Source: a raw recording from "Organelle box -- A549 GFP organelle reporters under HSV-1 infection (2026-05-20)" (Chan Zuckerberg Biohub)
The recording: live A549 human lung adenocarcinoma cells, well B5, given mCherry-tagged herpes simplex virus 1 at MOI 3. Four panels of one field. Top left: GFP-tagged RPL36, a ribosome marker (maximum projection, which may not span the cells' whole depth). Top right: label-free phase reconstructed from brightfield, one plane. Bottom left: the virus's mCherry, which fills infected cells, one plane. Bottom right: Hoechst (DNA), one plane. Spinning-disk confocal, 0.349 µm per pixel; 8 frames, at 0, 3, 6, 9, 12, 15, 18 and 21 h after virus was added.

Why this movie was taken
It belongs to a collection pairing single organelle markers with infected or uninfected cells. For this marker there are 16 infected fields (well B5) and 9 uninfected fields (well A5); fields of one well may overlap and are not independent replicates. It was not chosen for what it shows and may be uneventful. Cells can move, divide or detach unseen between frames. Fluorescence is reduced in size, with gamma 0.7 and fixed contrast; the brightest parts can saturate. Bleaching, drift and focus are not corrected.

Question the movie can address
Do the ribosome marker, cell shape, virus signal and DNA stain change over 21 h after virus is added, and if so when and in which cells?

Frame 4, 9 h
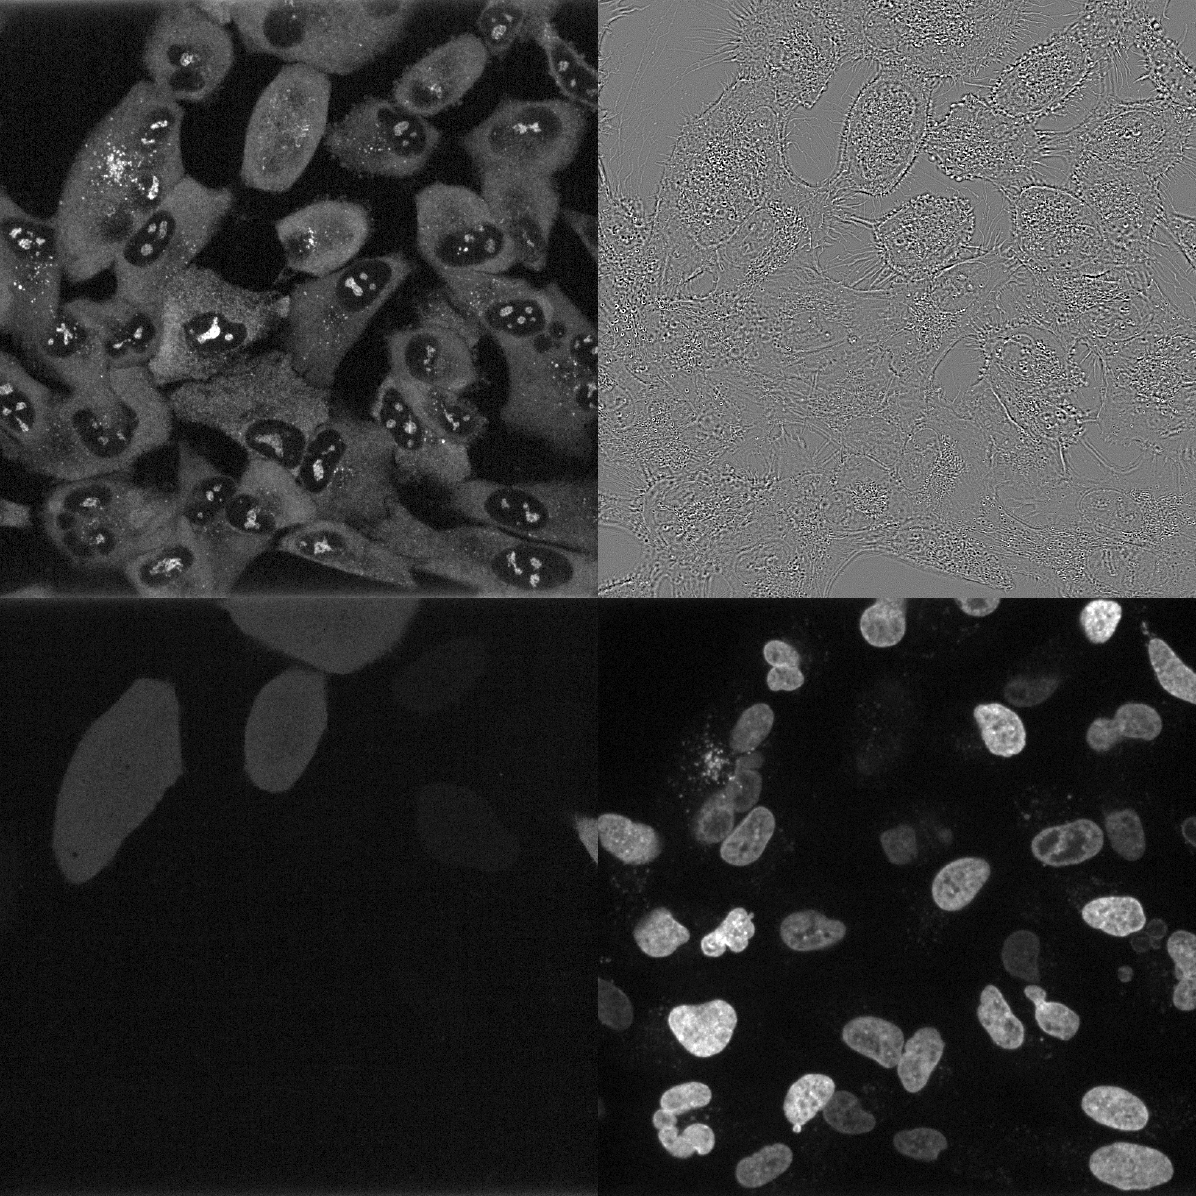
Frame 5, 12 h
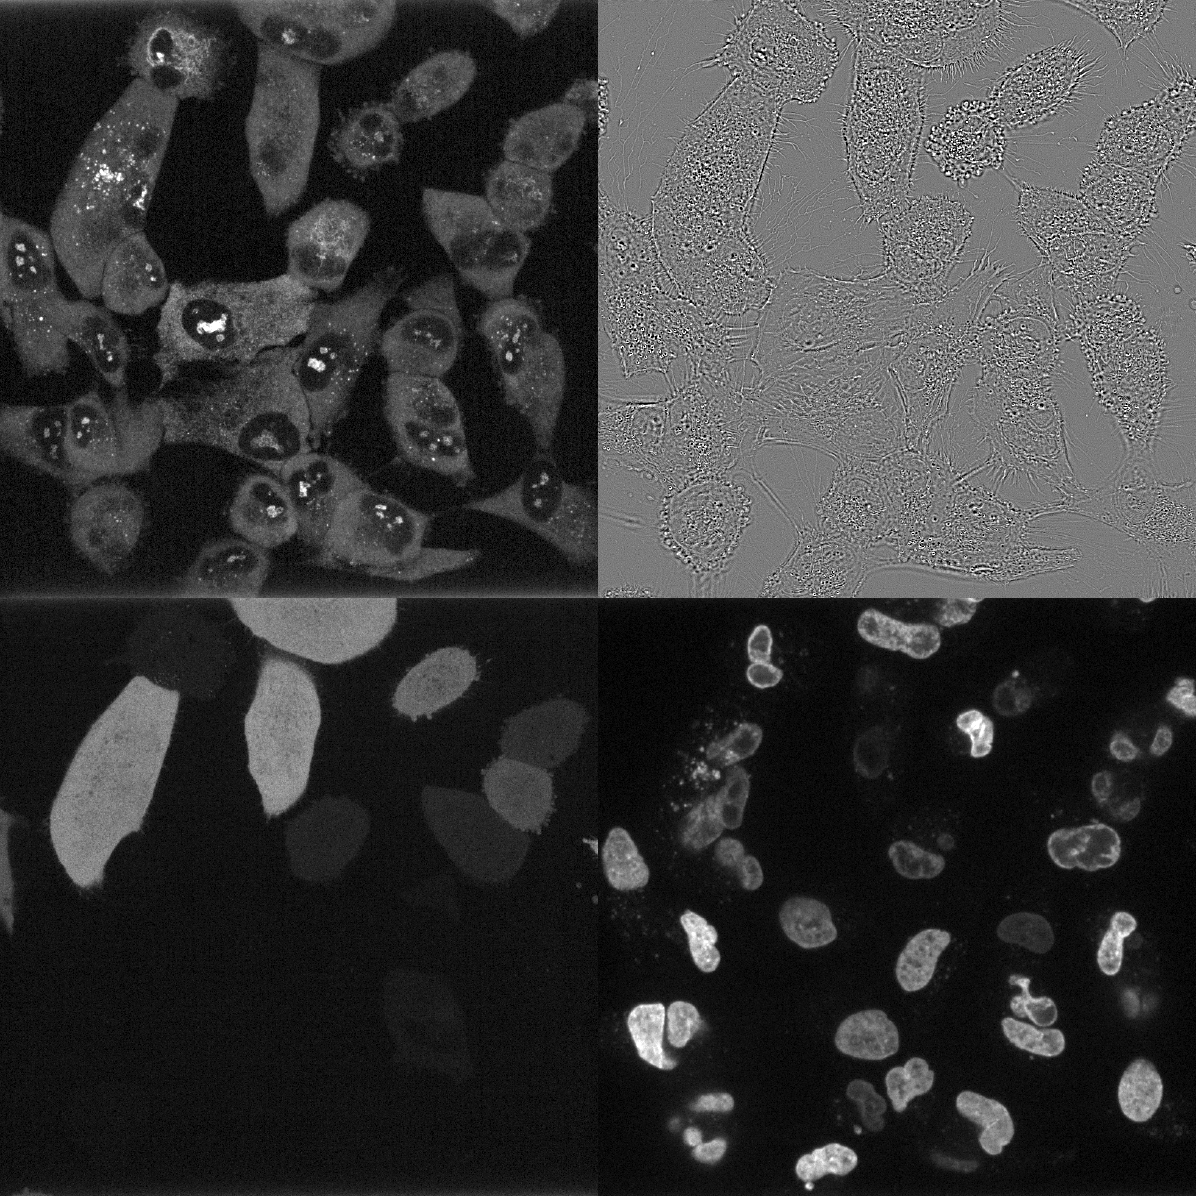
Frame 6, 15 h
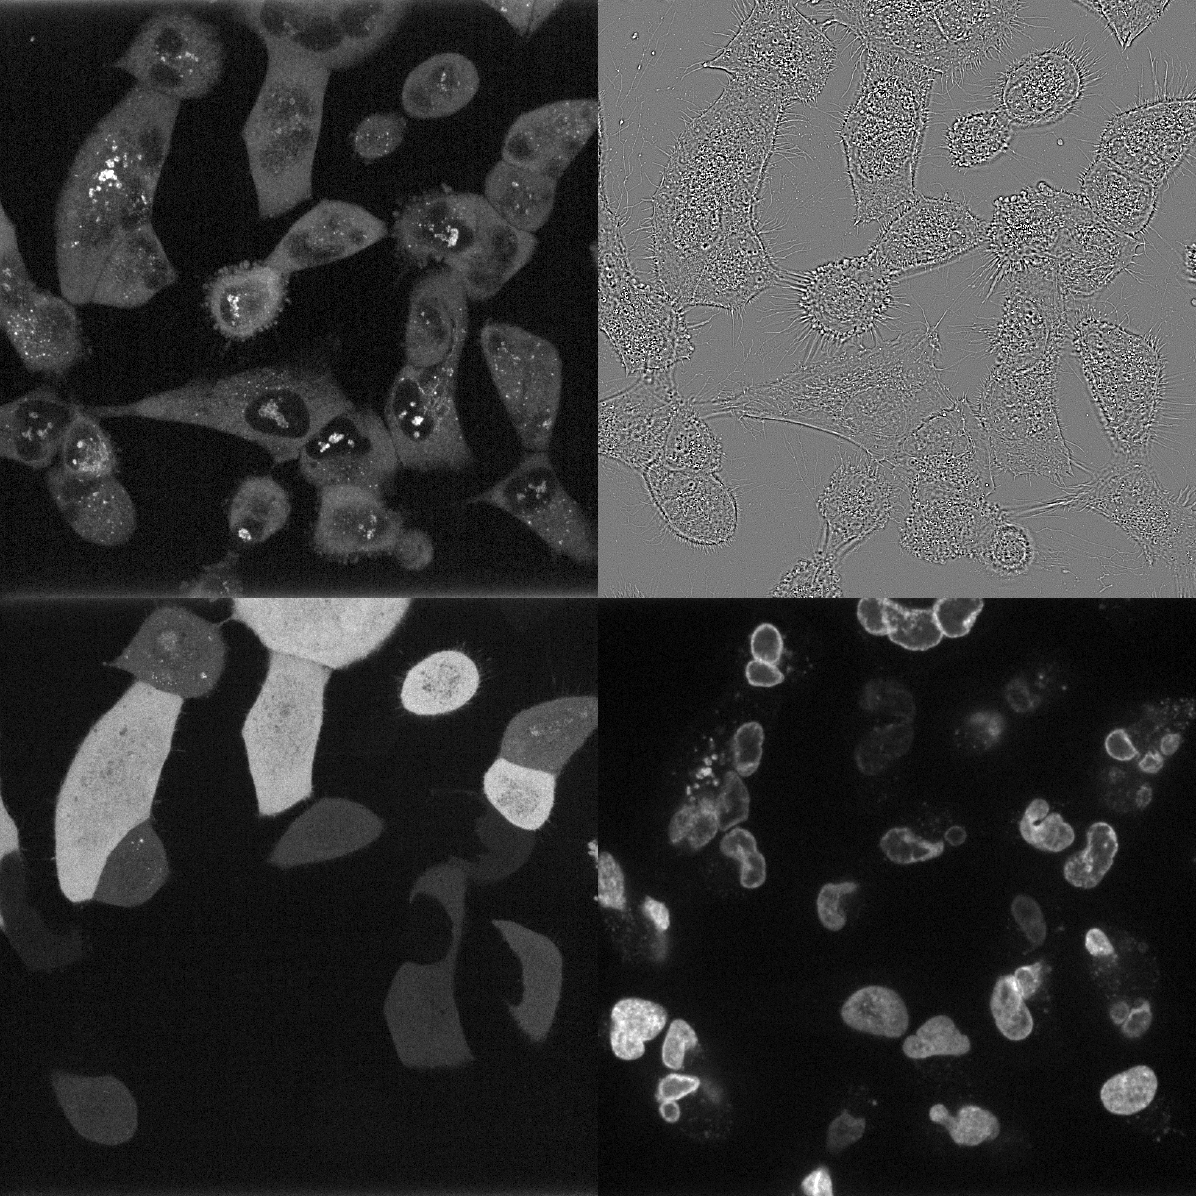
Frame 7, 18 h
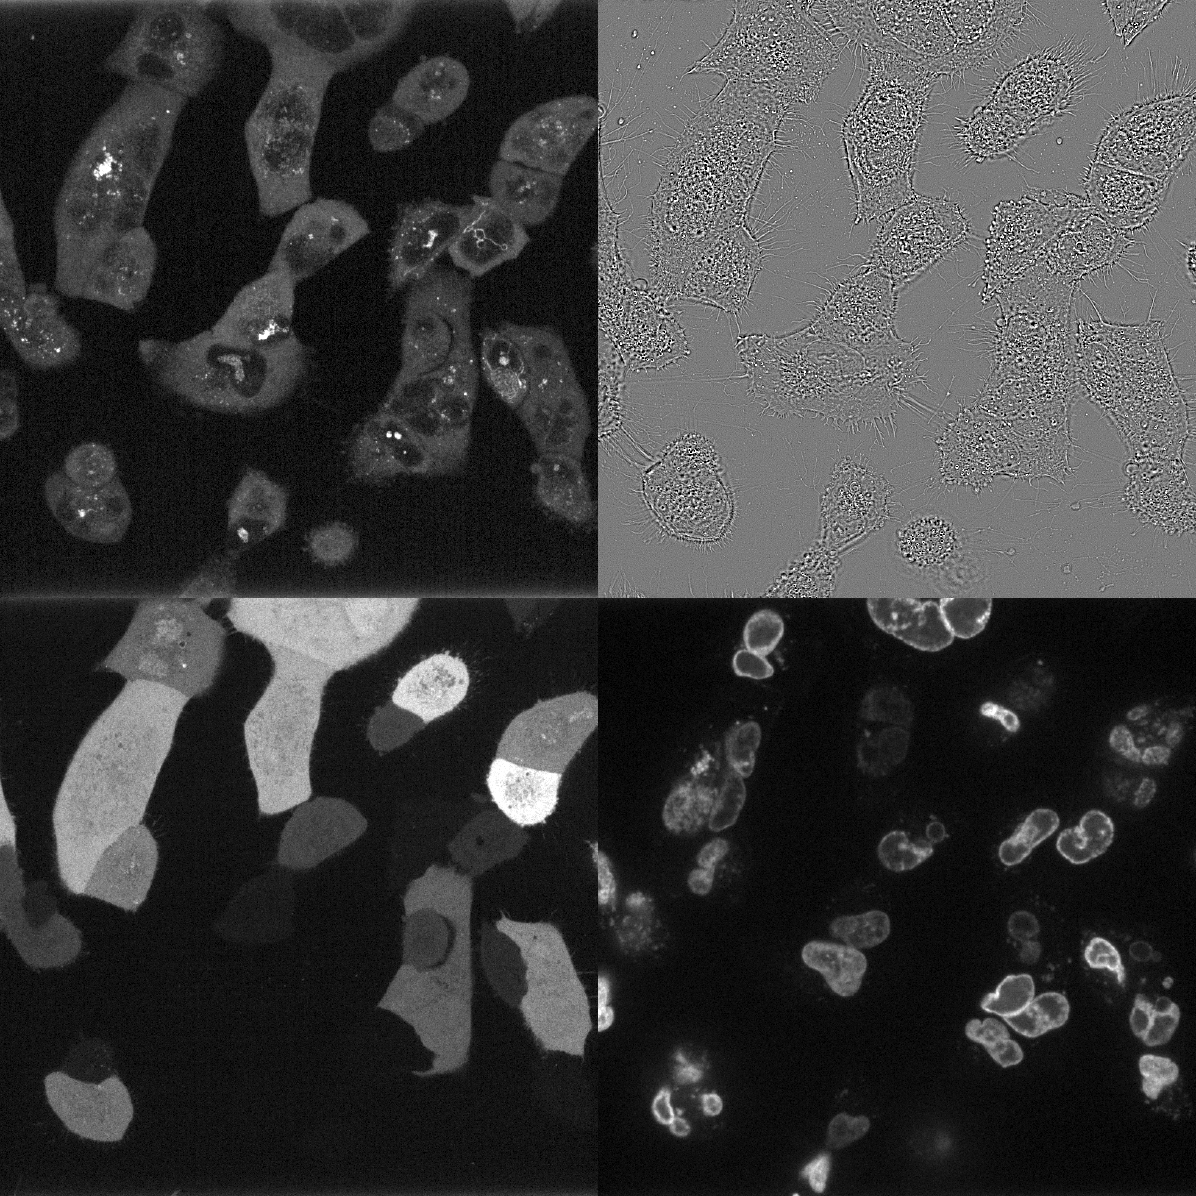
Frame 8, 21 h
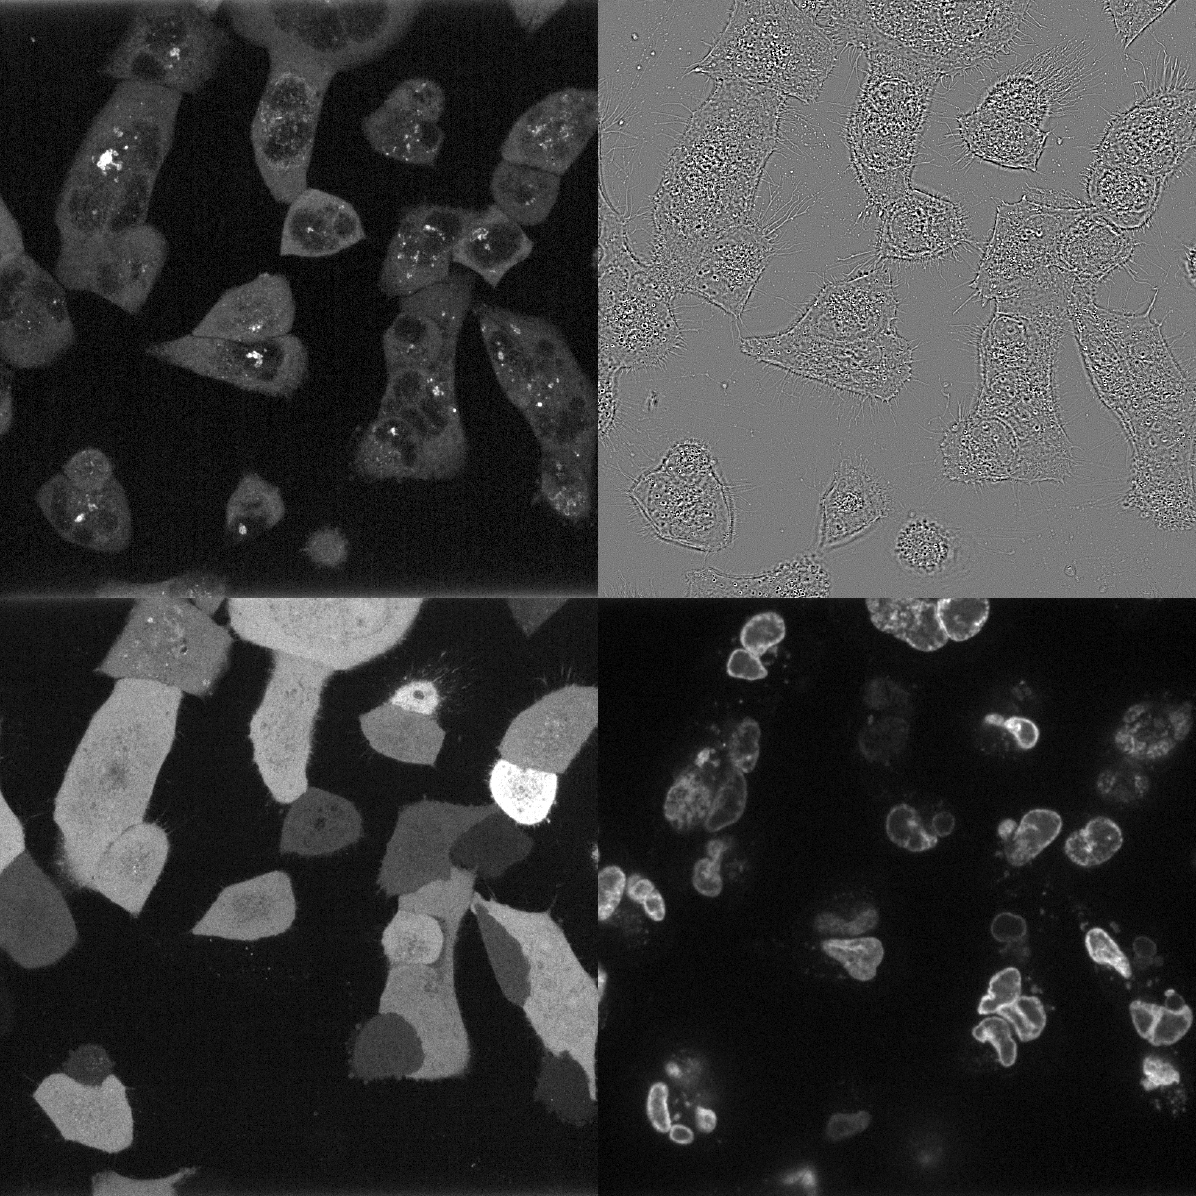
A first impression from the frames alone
An enclosed cell switches from mCherry-dark to brighter than its apparent host while keeping a sharp border. Frames: at 15 h the lower-right cell curves around a dark round profile; at 18 h the profile is dim and almost completely surrounded; at 21 h it is brighter than its surroundings, with a sharp edge. Passive mixing could not push it above the host, so it probably makes its own reporter. Inference: either an infected cell or syncytium engulfed a neighbour (cell-in-cell), or the neighbour lies above or below and the one-plane image makes it look enclosed. Engulfment would be an uncommon route of contact, and the inner cell seems to stay viable enough to express the virus.

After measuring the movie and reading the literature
Tucked-in neighbour lights up late, not visibly engulfed
One rounded cell lying in a notch of a virus-positive cell gained viral fluorescence later than its neighbour and overtook it, but one side stayed open to the medium in all three frames, so it looks like a late-lighting neighbour rather than a swallowed cell.

The decisive test, depth information on the mCherry boundary, could not be run, so enclosure is judged from one mCherry plane and a GFP projection. With that limit, one cell in three frames supports a plain reading.

Between 15 and 21 h a small rounded cell beside a larger mCherry-positive cell goes from dark to brighter than its neighbour. With display gamma undone and background subtracted, it carries 0.09, 0.47 and 1.40 times the neighbour's signal, unsaturated. The border stays sharp, with a narrow cleft on the right. Leakage should not lift it above the neighbour, so it probably makes its own reporter; that is inference, and cell thickness in one plane could affect the exact ratio.

The claimed enclosure is not seen. In both mCherry and GFP, 25-31% of the outline opens to medium with no resolvable host rim, in 3 of 3 frames, and at 21 h it protrudes beyond the neighbour. A maximum projection tends to hide a nucleus beneath cytoplasm. A presumptive covered nucleus in B5_3 is indeed filled in (about 0.85 of surrounding cytoplasm), whereas this cell's nucleus reads 0.20 of host cytoplasm at 21 h. This is one control, and at 15 and 18 h the reading is 0.40-0.47, when the host's own nuclei are also filled in at 18 h; thus only 21 h is informative. A thin sheet of host is not excluded.

Its rise from 18 to 21 h is the largest of nine cells read in this field, which counts against calling it ordinary for that interval. Unenclosed cells have nevertheless risen as fast or faster: two here from 12 to 15 h (+436, +355) and one in B5_1 (+522), against +299 to +330. Enclosure is therefore not needed to explain the speed.

Tucked, sharp-edged dim cells occur in 3 of 3 other infected fields of this well. Of four hand-picked comparison cells, all have an open flank or end by eye, but only one overtakes the cell beside it. Two of two uninfected fields show no mCherry rise, and no clear notch was found in them.

No paper accompanies the data. The nearest one opened, PMC5671993, reports onset of an HSV-1 mCherry reporter differing by more than 3 h between cells, which covers the principle; what remains is one cell's geometry. I put a late-lighting neighbour in a notch at about 82%, overlap as main cause at 8% and partial cell-in-cell at 7%. Whether the neighbour infected it is untested. The archive's GFP and phase stacks could decide the geometry.

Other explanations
1. Partial overlap, the cell slightly above or below the host margin. For: in B5_3 a dim-nucleus cell looks enclosed at 15 h, its nuclear GFP is filled in (0.85), and it is not resolved at 18 h. Against as the main cause: open flank and dark nucleus at 21 h. About 8% as the main cause; compatible with the best explanation as a contributor.
2. True or incomplete cell-in-cell (entosis, engulfment). For: rounded cell, one-sided crescent cleft, roughly 70% of outline bordered by cells, partial nuclear fill at 15-18 h. Against: open flank in 3 of 3 frames, no resolvable host rim there, no obvious crescent host nucleus. About 7%.
3. Transfer or fusion with the host. Against: ratio 1.40 and sharp edge. About 2%.
4. Optical or display artefact. Display gamma and saturation are excluded for the inner cell. Single-plane sampling could inflate the ratio if the round cell fills the plane more than the host. About 1% for the switch as a whole.

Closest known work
Nearest opened: PMC5671993 (passages): time-lapse of HSV-1 with an mCherry reporter in Vero cells at MOI 5; onset differs by more than 3 h between cells. Same: early and late cells in one culture. Differs: nuclear mCherry, Vero, about 12 h of imaging; the passages read say nothing about tucked cells. Left as new: only this cell's geometry, an anecdote.
PMC10907354 (passages opened): entosis review; inner cell in a large vacuole, crescent-shaped outer nucleus. Differs: open flank, no obvious crescent host nucleus here.
Not opened, abstracts only: PMC5505699 (entosis of adherent epithelial cells through mitosis); PMC6695441 (non-professional phagocytosis); PMC10901367 (heterogeneous single-cell HSV-1 kinetics); PMC3312246 (phagocytosis-like uptake of herpes virions).

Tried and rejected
Automatic nuclear-to-perinuclear GFP ratio for all nuclei as a covering test: too mixed late in infection; replaced by local readings with one presumptive covered control. Claim that the rise is ordinary for this field and interval: withdrawn, since it is the largest of 9 cells read from 18 to 21 h; comparable or larger rises exist at other times or in another field. Host bleed as the 18 h signal: rejected, about 9% at most against 47%. Same notch in uninfected A5_4 and A5_5: no clear match.

